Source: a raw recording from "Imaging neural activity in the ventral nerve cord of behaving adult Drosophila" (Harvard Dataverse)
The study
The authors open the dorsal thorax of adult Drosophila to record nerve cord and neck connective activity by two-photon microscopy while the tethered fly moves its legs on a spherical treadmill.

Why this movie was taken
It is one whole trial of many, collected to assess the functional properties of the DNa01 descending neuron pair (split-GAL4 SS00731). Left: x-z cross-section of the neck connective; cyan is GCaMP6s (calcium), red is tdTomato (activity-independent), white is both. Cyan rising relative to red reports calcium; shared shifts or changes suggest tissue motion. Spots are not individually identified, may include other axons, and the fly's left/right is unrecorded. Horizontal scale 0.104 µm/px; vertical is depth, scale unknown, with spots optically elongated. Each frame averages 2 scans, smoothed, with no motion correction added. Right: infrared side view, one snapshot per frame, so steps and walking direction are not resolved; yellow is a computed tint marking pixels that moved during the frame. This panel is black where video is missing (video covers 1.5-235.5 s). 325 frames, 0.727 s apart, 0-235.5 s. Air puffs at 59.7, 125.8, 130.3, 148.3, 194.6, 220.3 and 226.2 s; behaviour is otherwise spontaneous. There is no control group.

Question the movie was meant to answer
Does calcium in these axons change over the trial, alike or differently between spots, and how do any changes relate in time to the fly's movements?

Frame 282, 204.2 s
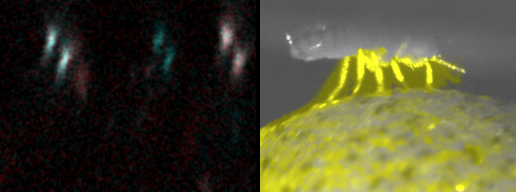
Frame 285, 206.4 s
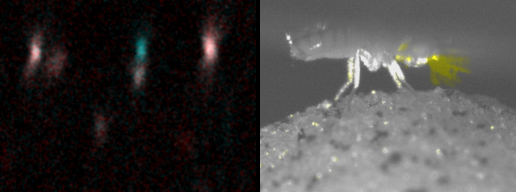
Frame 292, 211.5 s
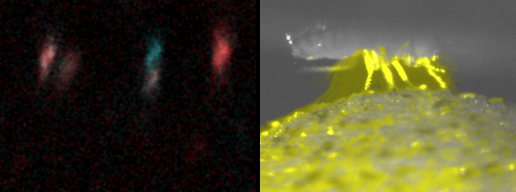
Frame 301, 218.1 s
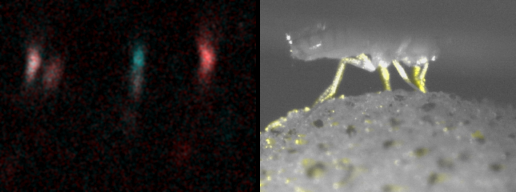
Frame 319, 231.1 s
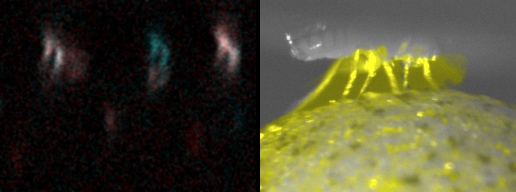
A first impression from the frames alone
After a restart one side joins at once and the other stays at rest level for seconds, with no fixed leader. Seen: near 210 s the left gains within about a frame and the right only after more than 3 s; after the 220.3 s puff the right gains with the movement while the left stays at its resting level for about 3 s of walking. Similar lags occur at 59.6-63 s (left late) and 156.3-158.5 s (right late). Known: GCaMP6s rise time can explain a lag of about a frame but not several seconds. Inference: walking can probably start with strong drive in only one of the pair, the second being added later, perhaps because bouts often begin with a turn. Weak firing on the late side could go undetected.

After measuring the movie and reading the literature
One-sided DNa01 signals when walking restarts
When a fly starts walking, the calcium signal on one side of a pair of steering neurons sometimes rises seconds before the other (4 of 13 starts from full rest), which fits the known left-right turning signal of these cells, although turning itself could not be measured here.

What could not be tested comes first. The explanation that matters, that a one-sided start is simply a turn, needs ball yaw. It is not in these movies and my attempt to recover it from ball blur failed. Cause is therefore inferred.

What is seen: DNa01 sends axons down each side of the neck, and when this fly restarts one side may brighten while the other stays at rest level. Near 210 s left climbs within about a frame and right follows about 3.6 s after movement began; after the 220.3 s puff right rises five-fold while left stays at rest for about 3.6 s. Red changes are about five-fold too small to cause it, although they correlate weakly to strongly with it depending on the movie. Averaging of two scans blurs both sides alike, by under a second, and cannot create lags of several frames.

How often: counting only the 13 restarts from full rest, 8 show a lag of at least two frames and 4 of at least three; 5 show none beyond one frame. It repeats in two of three other movies, covering two other flies, and is not clear in the third.

'No fixed leader' holds for the main movie only with a caveat: all three left-late rested restarts followed air puffs, both right-late ones were unprovoked (post hoc p about 0.02). A puff-evoked turn may set the leader in the first group; a fourth puff gave no lag.

Are restarts special? Raw measurements say so in two movies clearly and one marginally. But one-sidedness is easier to see from a dark baseline. In the main movie, walking windows that also start dark are just as one-sided as unprovoked restarts (0.25 each). In the other three movies restarts remain higher, without significance on few events. My earlier pooled control, which seemed to remove the effect, mixed movies and is withdrawn.

Nearest known work is the source paper: left and right DNa01 are only loosely correlated (r 0.53), each side's events accompany ipsilateral turning, and both accompany forward walking. Later recordings and imaging agree that right-left difference tracks rotation. A bout opening with a turn should then start on one side. What is left as new is the alignment to restarts: in what I read, DNa01 pair lags at onset are not reported; one study aligns DNa02 to starts and another excludes transitions from its DNa01 heatmaps.

So 'walking can begin with a strong calcium rise on only one side' is supported in 4 of 13 rested restarts. 'The second is added later' as a rule of initiation is not shown. Weak firing on the late side is untested.

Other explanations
1. One-at-a-time recruitment specific to bout onset, beyond turning: about 12%. For: raw |index| at restarts against walking 0.36/0.17 main, 0.21/0.10 other2, 0.48/0.25 other4 (shift p 0.014, about 0, 0.067), 0.11/0.10 other3 (p 0.39). Against: in main, unprovoked restarts equal low-start walking windows (0.25, n=8, against 0.25, 16 windows). Unresolved: with a looser cut-off restarts stay higher in other2 (0.21 against 0.12), other3 (0.11 against 0.04) and other4 (0.67 against 0.36), all p>=0.2 on 2-11 independent events. The pooled control (0.24 against 0.28) is confounded because 16 of its 18 windows come from main, so I do not rely on it.

2. Puff-evoked lateralised response: likely for frames 83 and 305, possibly 205, as a case of the best explanation. For: all 3 left-late rested restarts in main followed puffs (p about 0.02 post hoc). Against: frame 270 and the other4 puff show no right bias; puff direction was not found in the record.

3. Weak firing on the late side hidden by GCaMP6s nonlinearity: about 10% as main cause, plausible as contributor; not tested, needs electrophysiology.

4. Motion, focus or neighbour contamination: under 3%, despite the small correlated red change.

5. Indicator rise time: rejected for lags of >=3 frames, because the partner rises within 1-2 frames. For 2-frame lags, noise and slow rise remain possible.

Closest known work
Nearest opened: PMC6197219 (source). Same cells, line and data; one-sided activity predicts ipsilateral turns. Left over as new: only the alignment to restarts and the size of the lag.

PMC12279373 (opened, passages): dual left/right DNa01 patch recordings, rotation follows the firing difference; DNa01 predicts sustained low-gain steering. Its Fig. 6B aligns DNa02, not DNa01, to starts and stops (firing rises about 250 ms before movement).

PMC12778575 (opened, passages): calcium imaging of DNa01 in 10 flies; right-left difference correlates with rotation; the Fig. 2A heatmaps exclude walk/no-walk transitions.

PMC9605690 (opened, passages): descending populations, many walk-encoding cells encode turning; no DNa01 pair lag seen.

Abstract only, not opened: PMC4205811 (saccadic body turns in walking flies), PMC11186778 (command-like descending neurons recruit others).

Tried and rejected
- Yaw from ball blur and tint (tint model): cross-validated r 0.10, -0.19, -0.14, 0.25; only other4 beat its shuffled 95% level (0.17); single-feature signs inconsistent. No positive control, so it counts for nothing either way (a check failed).
- Pooled low-start control: withdrawn as confounded by movie; per-movie result in a check is 'no excess' in main and 'unresolved' in the others.
- Earlier statement that the lag is in 3 of 3 other movies: corrected to 2 of 3.
- Motion/red explanation: rejected.
- Averaging and projection: each frame averages 2 scans and is smoothed in display, which blurs about 0.7 s and can make lags of 1 frame meaningless; it acts on both sides alike and cannot make lags of >=3 frames. One cross-section is shown, not a projection; z-motion would show in red.
- Display: gamma was undone; per-channel contrast is fixed; few saturated pixels. Whole trial, no excerpting. Ball-motion onset is known to about 1 frame.

